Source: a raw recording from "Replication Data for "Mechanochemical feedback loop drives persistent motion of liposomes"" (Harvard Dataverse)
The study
A cell-free system with no living cells. Purified E. coli MinD (an ATPase that binds membranes with ATP) and MinE-His (which stimulates MinD's ATP hydrolysis and release) are combined with cell-sized liposomes on a negatively charged supported lipid bilayer and imaged by confocal microscopy. The paper's defaults are 2.5 µM MinD, 5 µM MinE (20% Atto488-labelled) and 2.5 mM Mg-ATP; not confirmed for this run.

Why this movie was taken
The recordings vary buffer salts, lipid phase separation and MinE tag position. Here the liposomes are phase-separated (DOPC/DOPG/DSPC/cholesterol), in 0 mM MgCl2 and 100 mM KCl. Panels, left to right: MinE (green), lipid dye (red), merge; identities are inferred. The dye labels the disordered phase, so ordered domains are dark; by the paper's default it is in both bilayer and liposomes. MinD is not shown. Seen from above; single plane or projection unknown. It is probably one crop of a larger acquisition (run 3838). 158 frames, 100 s apart, clock 00:00:00 to 04:21:40. Scale bar 5 µm; about 0.050 µm/pixel after 4x enlargement. Time of protein addition is unknown. Gamma 0.85 applied.

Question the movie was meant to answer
How are the MinE and lipid signals distributed over time on the bilayer and liposomes, and what, if anything, changes in the liposomes under these conditions?

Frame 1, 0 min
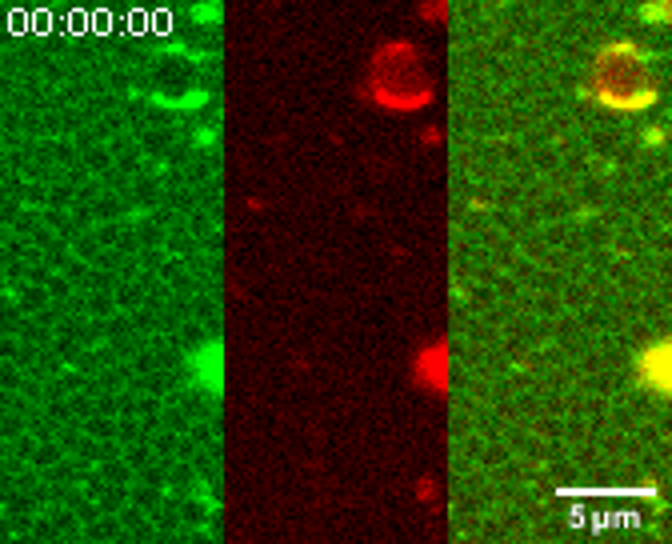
The system is a reconstituted MinDE reaction on two kinds of membrane, a flat anionic bilayer and liposomes resting on it. ATP-bound MinD dimerises and inserts its amphipathic helix into the membrane, preferring anionic lipid. It recruits MinE, which stimulates ATP hydrolysis and releases MinD to be recharged. On flat bilayers in other work, this cycle produces travelling waves and other patterns. Here the liposomes also carry phase domains: DSPC and cholesterol should form the ordered phase, while DOPC and DOPG, and with them most negative charge, should form the disordered phase that takes up the dye. The experiment asks where MinE gathers and whether the liposomes change as the proteins cycle.

At the start, MinE is already on the membranes, so the reaction is under way. On the roughly 3.5 µm liposome, MinE lines a crescent on one side and a weaker cap opposite, both on dye-rich membrane. One flank, with almost no dye, is probably an ordered domain and lacks MinE; the other flank has dye but little MinE. Disordered membrane therefore seems needed for MinE, probably through unseen MinD bound to DOPG, but is not enough. A second liposome or aggregate, cut off by the crop, is strong in both signals. Across the bilayer MinE is faintly mottled, with no clear wave; one frame cannot show whether it is cycling.

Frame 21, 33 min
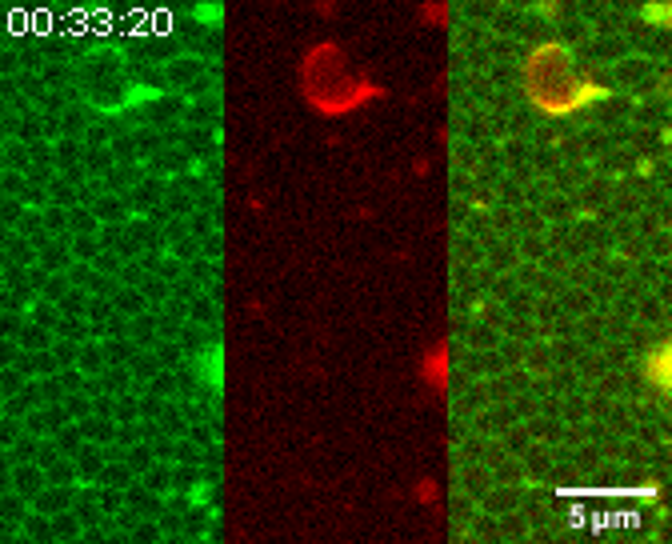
The Min reaction on the bilayer has organised itself: MinE, faintly mottled before, forms a mesh of bright borders around MinE-poor patches about 1 µm wide. The mesh can be made out by about 7–13 min and sharpens gradually up to 33 min, staying largely in place from one 100 s frame to the next. The lipid dye shows no visible matching mesh, so this is probably a MinDE reaction pattern, not lipid domains. MinD is not imaged, so whether it lies in the borders or the patches is unknown, and faster cycling would be missed.

The liposome has moved about 3.4 µm, roughly its own diameter, on a gently curving path, while small bilayer spots stayed put. This rules out stage drift, though not flow or loose tethering; the cut-off neighbour has partly withdrawn from view. The dye-poor domain faces backward for the first 20 min. MinE stays brightest on the rear part of one dye-rich flank and sparse on the dye-rich leading edge, so disordered lipid alone does not set where it gathers. An uneven Min layer could bias adhesion or membrane tension and so drive the motion, but this is a guess. By 33 min the liposome's trailing side has drawn out into a MinE-rich, dye-rich point, suggesting local adhesion or pulling.

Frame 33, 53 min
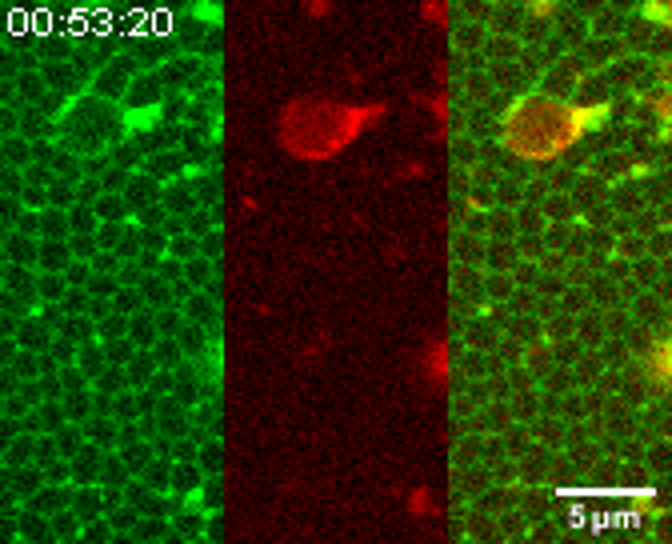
The liposome is being held at its MinE-rich tail while its body is pushed or pulled around it. The body glides about 2.5 µm in 20 min (roughly 0.12 µm/min), swinging from one side of the tail to the other, while the tail shifts only about 1 µm. The tail therefore acts as a loose, slipping anchor, probably where membrane adheres to the bilayer. MinE thickens there into a broad patch while staying weak around the dye-rich body. Because motion now runs across the tail axis, the earlier "trailing side" label no longer holds, and a simple MinE-driven rear is less likely. The dye-poor arc turns by about 50° with the swing, and the dye- and MinE-rich tail turns by a similar amount. The liposome therefore seems to pivot as a unit, carrying its domains with it; the arc also becomes less dark, perhaps as the ordered domain tilts, but it does not vanish.

On the bilayer, MinE's mesh sharpens further by about 43 min and then persists. Stationary Min patterns, including labyrinths, are known with MinE-His when MinD is high relative to MinE [PMC8155659]. Straight MinE strands form beside the liposome without matching dye, so the liposome or its motion may be locally distorting the pattern.

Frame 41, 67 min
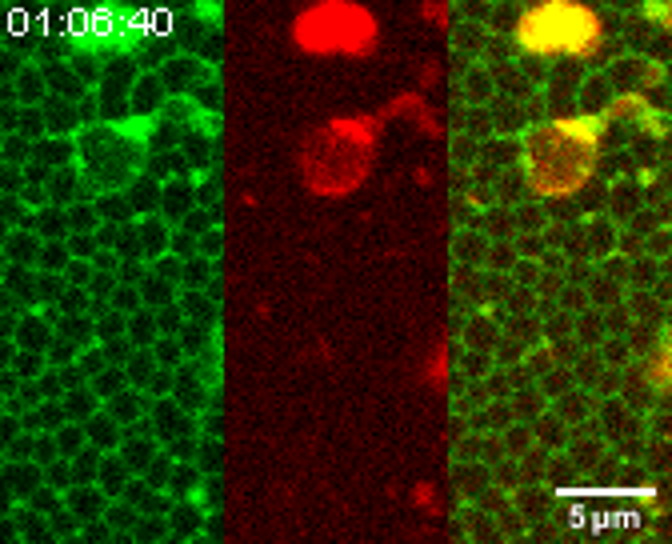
The liposome is being gathered in against its anchor and then joined to neighbouring membrane. Its body keeps swinging past the tail at a similar pace (about 1.8 µm in 13 min), while the tail shortens and, by 65 min, has spread into a broad cap rich in MinE and dye along the liposome's edge. Because lipid thickens there along with MinE, the cap is probably folded or bunched membrane with Min protein on it, not just protein. A dye-positive neighbour approaches, and by 67 min an arched strand carrying both signals runs from it to the cap. This could be a pulled tube or adhering membrane; the images cannot show whether the two have fused.

A large object, saturated in both signals, arrives abruptly at 63 min, within one 100 s interval, and is probably a drifting liposome or aggregate.

On the bilayer, the Min pattern starts to reorganise at the same time: from 63 min MinE drains from the patches, which darken to roughly two-thirds of their earlier brightness while the borders change little, and the mesh changes much faster than before. A focus shift could contribute to the contrast but would not rearrange the borders. The straight strands beside the liposome have given way to enlarged patches, so that distortion was temporary and the pattern still remodels.

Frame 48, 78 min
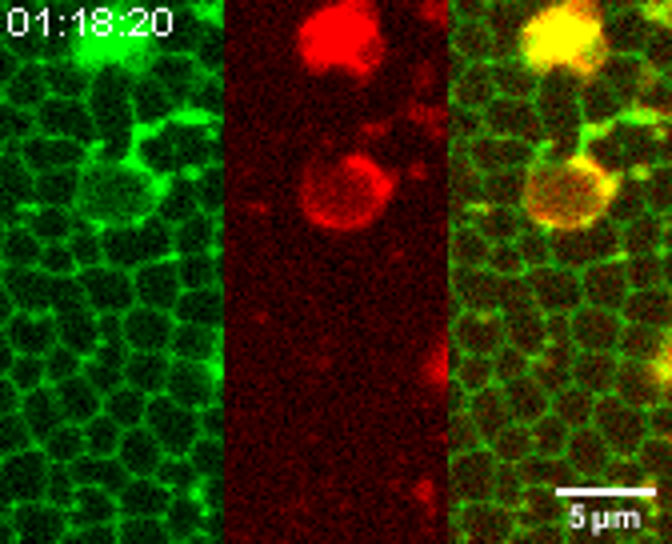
The bilayer's Min pattern is coarsening: spacing between MinE-poor patches widens from roughly 1.7 to 2.3 µm, mostly between 67 and 73 min, leaving fewer than half as many patches and cleaner borders. The dye again shows no visible matching mesh, so MinE is reorganising while the bilayer lipid stays nearly even. MinE need not be carrying MinD with it: in a related run of this dataset at higher KCl, where MinD was imaged, MinD showed no matching mesh and was slightly lower at MinE borders. Patches may merge as the balance of Min binding and release shifts, but 100 s sampling cannot show how each border is lost.

The liposome is drawn away from its neighbour and then partly released. As its body moves about 2 µm, the cap narrows to a neck by 73–77 min. Within the next 100 s, the dye-rich knob flattens into the rim and a blunt shoulder appears beside it, as if tension relaxed and membrane was taken back. The strand's lipid fades to fragments while MinE stays bright and borders a large MinE-poor patch. This favours a thinning membrane link with Min protein persisting along its path over stable fusion, although the lipid may have left focus.

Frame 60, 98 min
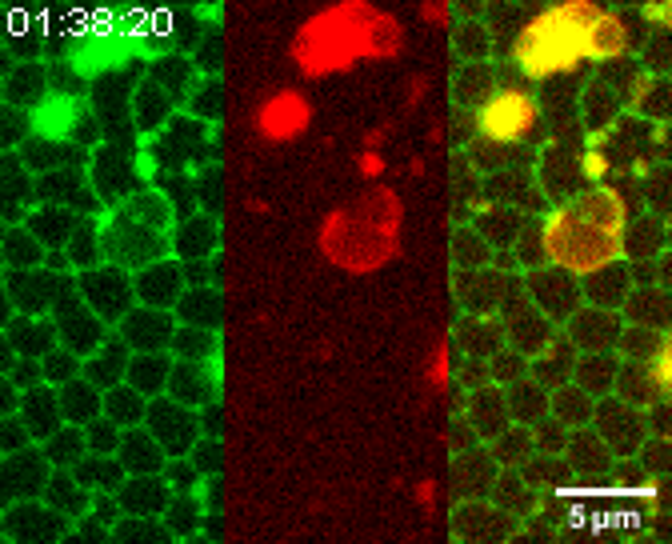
The liposome loses its anchor, apparently by leaving a piece of membrane behind. By 82 min its cap has gathered again into a dye-rich knob, so the earlier relaxation was temporary. From 85 min the knob's tip stays nearly still as a bead while the body moves about 2 µm away over the whole interval. The connection narrows, the liposome stretches toward the bead by 92 min, and by 98 min a clear gap separates them. The bead keeps both lipid and MinE, so it is probably a membrane bud or adhesion remnant that was pinched off or torn away, though a thin tether could remain undetected. Min protein could promote adhesion or curvature here, but drag on a stuck patch would also suffice.

The freed side bends and rounds as a dye-poor notch reappears, probably an ordered domain turning back into view. MinE still borders this notch, or lies on the bilayer beneath it.

The MinE mesh persists without clear further coarsening, while the bright strand by the bead breaks into spots. Another lipid- and MinE-rich object arrives by 98 min.

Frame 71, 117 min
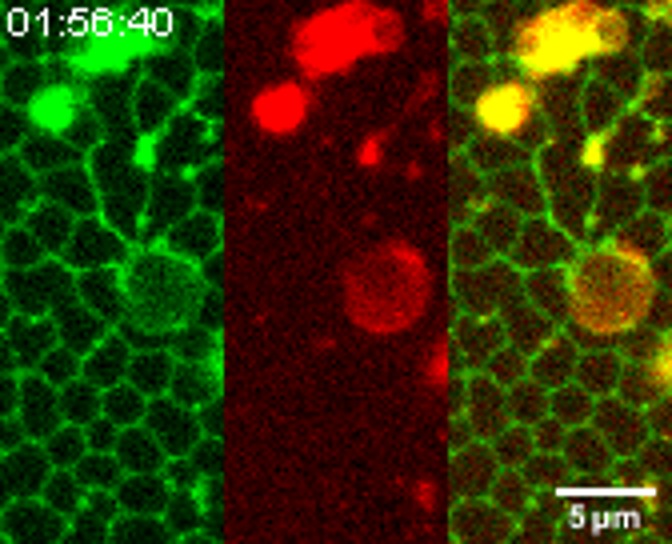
The liposome keeps migrating after its apparent detachment, travelling about 3.2 µm from the nearly stationary bead. It averages roughly 0.17 µm/min, faster than the 0.11 µm/min of the previous 20 min. That would fit an anchor that had been holding it back, but it had moved almost as fast for short spells while still attached, so the anchor's drag is not proven. The notch closes by 105 min and the vesicle rounds up, perhaps through domain reorientation and relaxation after release. The dye-rich rim later shifts from the lower-left side toward the upper right, so the vesicle may be rolling or its domains rearranging.

Two MinE strands lengthen behind it, one from the bead and one alongside, and converge on its MinE-rich trailing edge. They enclose a long MinE-poor lane where it had been. With almost no matching dye, apart from a faint spot near the liposome by 113–117 min, they are probably Min-pattern borders stretched by the moving vesicle, though lipid tubes too thin to detect would keep it tethered. MinE is about 1.3–1.4 times brighter along the trailing than the leading edge, but whether this bias drives or follows motion is unresolved.

Beside the bead, the broken strand re-forms by about 107 min; elsewhere the mesh barely changes, so remodelling is mainly local.

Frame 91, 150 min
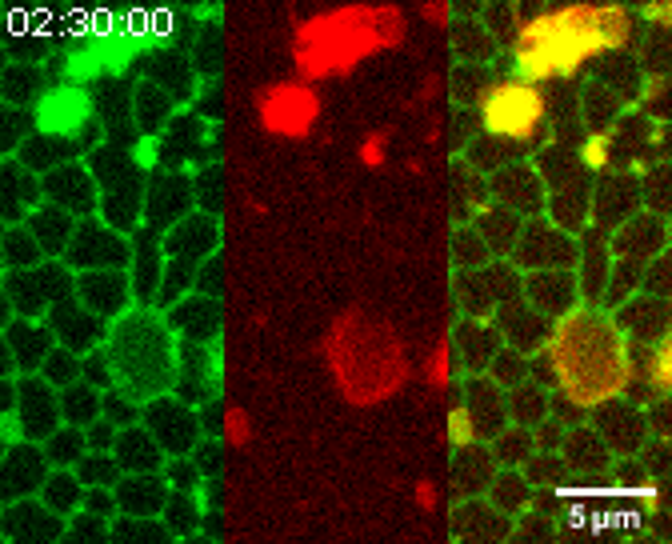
The liposome keeps migrating away from its bead and leaves a Min pattern in its wake that the bilayer holds in place. It travels about 3.9 µm in 33 min (roughly 0.12 µm/min, slower than before), while the bead and most of the mesh stay put. The point where the two MinE strands met its rear at 117 min remains nearly fixed, and two new, roughly parallel strands extend from there, flanking a MinE-poor lane just over 1 µm wide. MinE borders also persist beside the path after the vesicle passes. Such pinned, kinked, dye-free strands fit Min borders on the bilayer better than one taut lipid tether, though undetectably thin tubes remain possible.

The liposome deforms as it moves: its MinE-rich rear flattens by 122–128 min, it rounds at 133 min, then stretches along its path by 145 min and becomes asymmetric. Uneven adhesion or domain reorientation could explain this. The trailing MinE bias weakens toward 150 min, from about 1.4 to 1.15 times the leading edge, while motion continues, so a strong bias seems unnecessary for movement.

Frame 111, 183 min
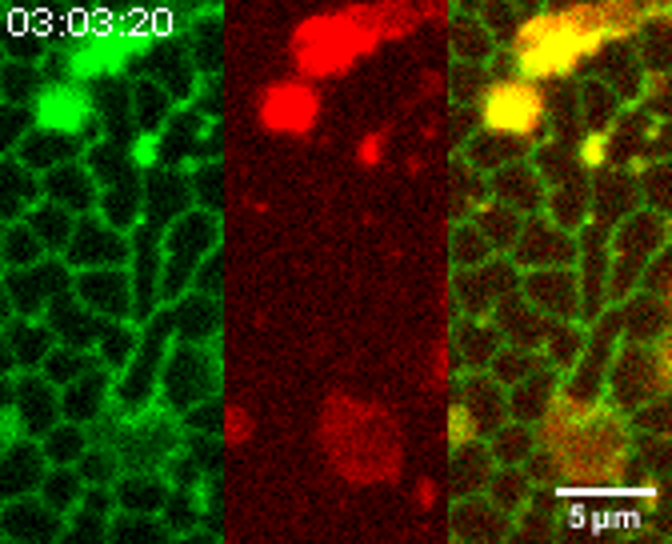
The liposome moves on by pushing out a new lobe and emptying itself into it. It covers about 4 µm in 33 min (roughly 0.12 µm/min on average), tapering toward its front by 162 min. At 165–170 min its leading edge is blunt and bright in both dye and MinE. At 170–172 min a dye-filled, MinE-poor lobe bulges out beside that edge. Over the next few minutes the lobe grows while the older, MinE-rimmed part shrinks to a blunt extension behind, which is taken up by 183 min. The liposome is at its fastest of this interval, about 0.17 µm/min, during the transfer. Uneven adhesion, line tension between lipid phases, or a weak spot where little MinE is bound could start such a lobe; the movie does not choose. By 183 min MinE and dye fill the footprint diffusely. The bilayer mesh stays equally sharp, so this is more likely a change in contact than a focal shift, and lipid mixing is not shown.

MinE's trailing bias nearly disappears at 160–170 min, when the leading edge is bright, and returns as the old lobe is drawn in. Behind the vesicle, the Min pattern adds another dye-free pair of strands flanking a MinE-poor lane about 1.5 µm wide. The older strands stay nearly fixed beyond it, supporting a wake laid down in segments on the bilayer.

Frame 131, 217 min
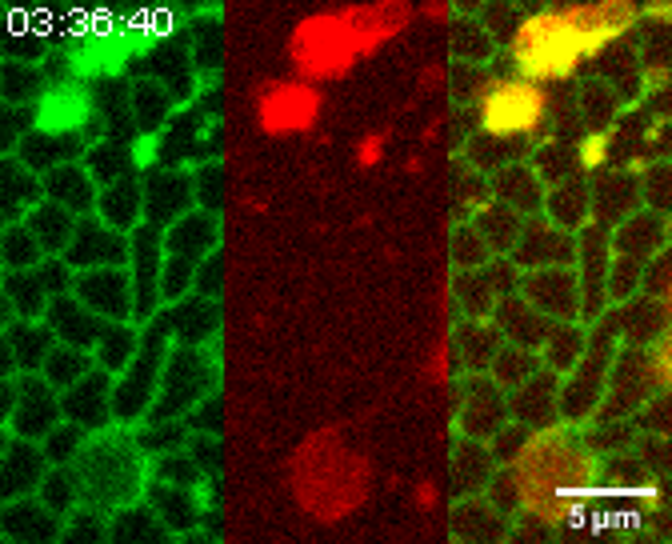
The liposome stays intact and keeps migrating, but slows and turns. It covers roughly 2.5 µm in 33 min (about 0.07 µm/min), veering toward the side that now leads. Its dye-filled footprint stays compact at about 4–4.5 µm, so the diffuse look at 183 min was not the start of progressive spreading or collapse. A flattened contact or an optical section near its base would explain the missing lipid rim.

MinE recovers a sharper border from 188 min and stays strongest at the rear, about 1.5 times the leading edge, throughout the slowdown. The strand ends that meet the liposome there may add to this signal. A strong rear bias therefore does not bring faster movement, which argues against a simple push from behind. The liposome's edge turns angular at 200–212 min, with a blunt point on the leading flank, then rounds, probably as local adhesions form and release.

As the liposome leaves, MinE borders rebuild the mesh on vacated bilayer beside it, and the latest MinE-poor lane closes behind its rear. The older lanes barely move, and elsewhere a few large patches seem to gain faint dividing borders, so the pattern is largely held but still capable of local reorganisation.

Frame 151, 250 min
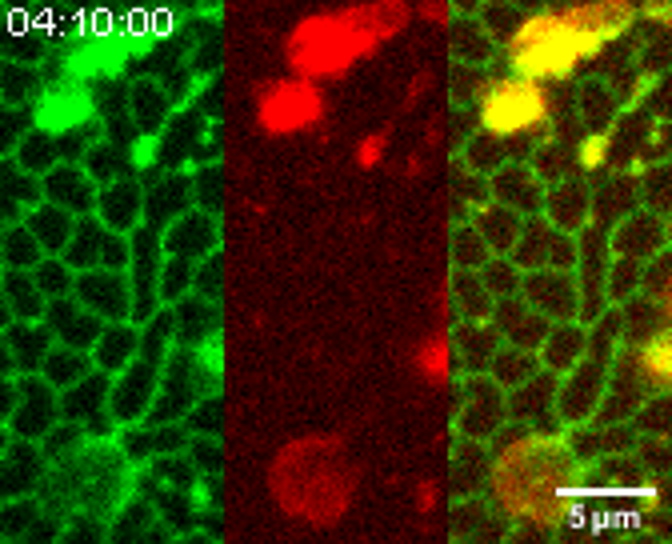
The liposome has nearly stalled, while the Min pattern keeps refilling its wake. It creeps about 1 µm in 33 min (roughly 0.03 µm/min, less than half its last pace) toward the side that already led, and remains intact at about 4–4.5 µm. Stronger adhesion or a weaker Min-driven push could explain the slowing. MinE stays concentrated along its rear throughout, about 1.5 times the leading edge, so a rear bias does not guarantee fast movement. By 245–250 min the lipid has a clearer leading rim and a dimmer trailing side, probably an ordered domain returning to view or a change in contact.

On the bilayer, the younger wake lane is being closed off: by 250 min the free tip of one of its strands extends and joins the MinE border beyond it, sealing the lane's open upper end. The older, straighter lane stays open. A large patch nearby also gains a dividing border, with no matching dye. This supports reaction-made borders and shows that even long-held lanes remodel, now toward smaller patches, the reverse of the earlier coarsening. The mesh looks blurred near 223 min and then recovers, a brief loss of focus. From 235 min the MinE- and lipid-rich neighbour at the crop's edge, largely withdrawn since the first hour, comes back into view.

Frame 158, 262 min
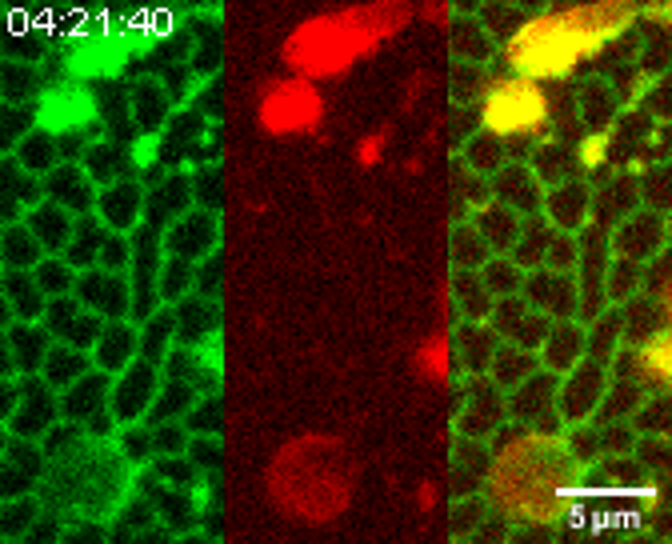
The liposome has all but stopped, while the Min pattern on the bilayer keeps splitting into smaller patches. The vesicle shifts only about 0.15 µm in 12 min, close to what can be measured, and remains a round footprint of roughly 4–4.5 µm. MinE still lines its rear flank, so this bias persists without appreciable movement. That points to adhesion, or a weaker driving force, limiting motion, though neither is measured. The dye rim remains uneven, dimmer toward the rear, consistent with an ordered domain or unequal contact.

A MinE border grows across the younger wake lane, faint at first and complete by 258–262 min, closing off a rounded patch in its lower part, and nearby wide patches gain faint dividing borders. The dye shows no counterpart. The Min reaction is therefore still redistributing protein, probably because overly wide MinE-poor regions become unstable and nucleate new borders. The older, straighter lane remains open, so relaxation toward a uniform mesh is slow and incomplete when the recording ends.

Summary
ATP-bound MinD binds anionic membrane and recruits MinE, which stimulates hydrolysis and release. This movie shows only MinE and lipid dye. MinE was faintly mottled on the bilayer at 0 min and formed a fine mesh from about 10 min. At 63–78 min it drained from the patches, and the mesh coarsened to fewer than half as many patches, then persisted with local remodelling. MinE contrast rises at the same time in another crop of this run, so the liposome probably did not cause it. The dye showed no visible matching mesh in single frames; in averages the bilayer is only about 10% brighter along MinE borders, which could be bleed-through.

One liposome travelled about 21 µm net across this mesh. It pivoted around a MinE- and dye-rich tail (33–67 min), then apparently left a membrane bead behind (85–98 min). It continued at 0.12–0.17 µm/min, at 170–183 min by emptying into a new, MinE-poor lobe, then slowed after about 190 min and nearly stalled by 250–262 min. MinE was usually enriched at its rear, least at 27–47 and 160–170 min and steadily during the slowdown. Its path became paired MinE strands flanking MinE-poor lanes, which later partly closed into smaller patches. What powered the movement remains unknown.

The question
Partly answered. On the bilayer, MinE changes from mottled (0 min) to a fine mesh (about 10 min onward) and then a coarse one (from about 73 min), while the dye stays nearly even. On the liposome, MinE lies on dye-rich membrane at 0 min, though not on all of it, and later gathers at the tail or rear (67, 117, 262 min), so disordered lipid alone does not set its distribution. The liposome migrates, deforms and apparently sheds membrane (85–98 min), yet stays intact. Its dye-poor region turns with the pivoting body early on and is later hard to follow, so domain mixing is not shown. Other liposomes in this run also move and leave MinE strands. Still, without visible MinD or an ATP-free or Min-free control, the movie cannot assign these changes to Min activity, the salts or phase separation. In other work, travelling Min waves caused no visible mechanical effect on vesicles resting on a bilayer, although Min oscillations spread flat vesicles by adhesion, more slowly without added Mg and at 100 mM KCl [PMC7986748].

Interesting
The bilayer keeps a record of the liposome's path: paired strands (150–183 min) outlast its passage, then borders close parts of the younger lane (250–262 min). The Min reaction may have a preferred patch width that it restores slowly. I am confident of the pattern, less of the mechanism. MinD may not share the MinE mesh: in a related run at 150 mM KCl it was, if anything, slightly lower at MinE borders. Imaging labelled MinD and MinE every second, with FRAP, would test turnover in the borders.

Rear MinE enrichment is weakest just before the fast lobe transfer at 170–180 min and strong during the stall. It may be a consequence of motion or contact, or a drive opposed by adhesion; bilayer strands ending at the rear may also add signal. I am moderately sure that more enrichment does not mean faster movement. Tracking many liposomes, with ATP depletion or hydrolysis-deficient MinD, would test causality.

The liposome's outline grows from about 3.5 to 4.5 µm, mostly by about 115 min, although it apparently sheds membrane. It may have settled or flattened, widening its contact, or taken up lipid; a focal change could also explain it. My confidence in real growth is low. Z-stacks and differently dyed bilayer and liposomes would distinguish these.

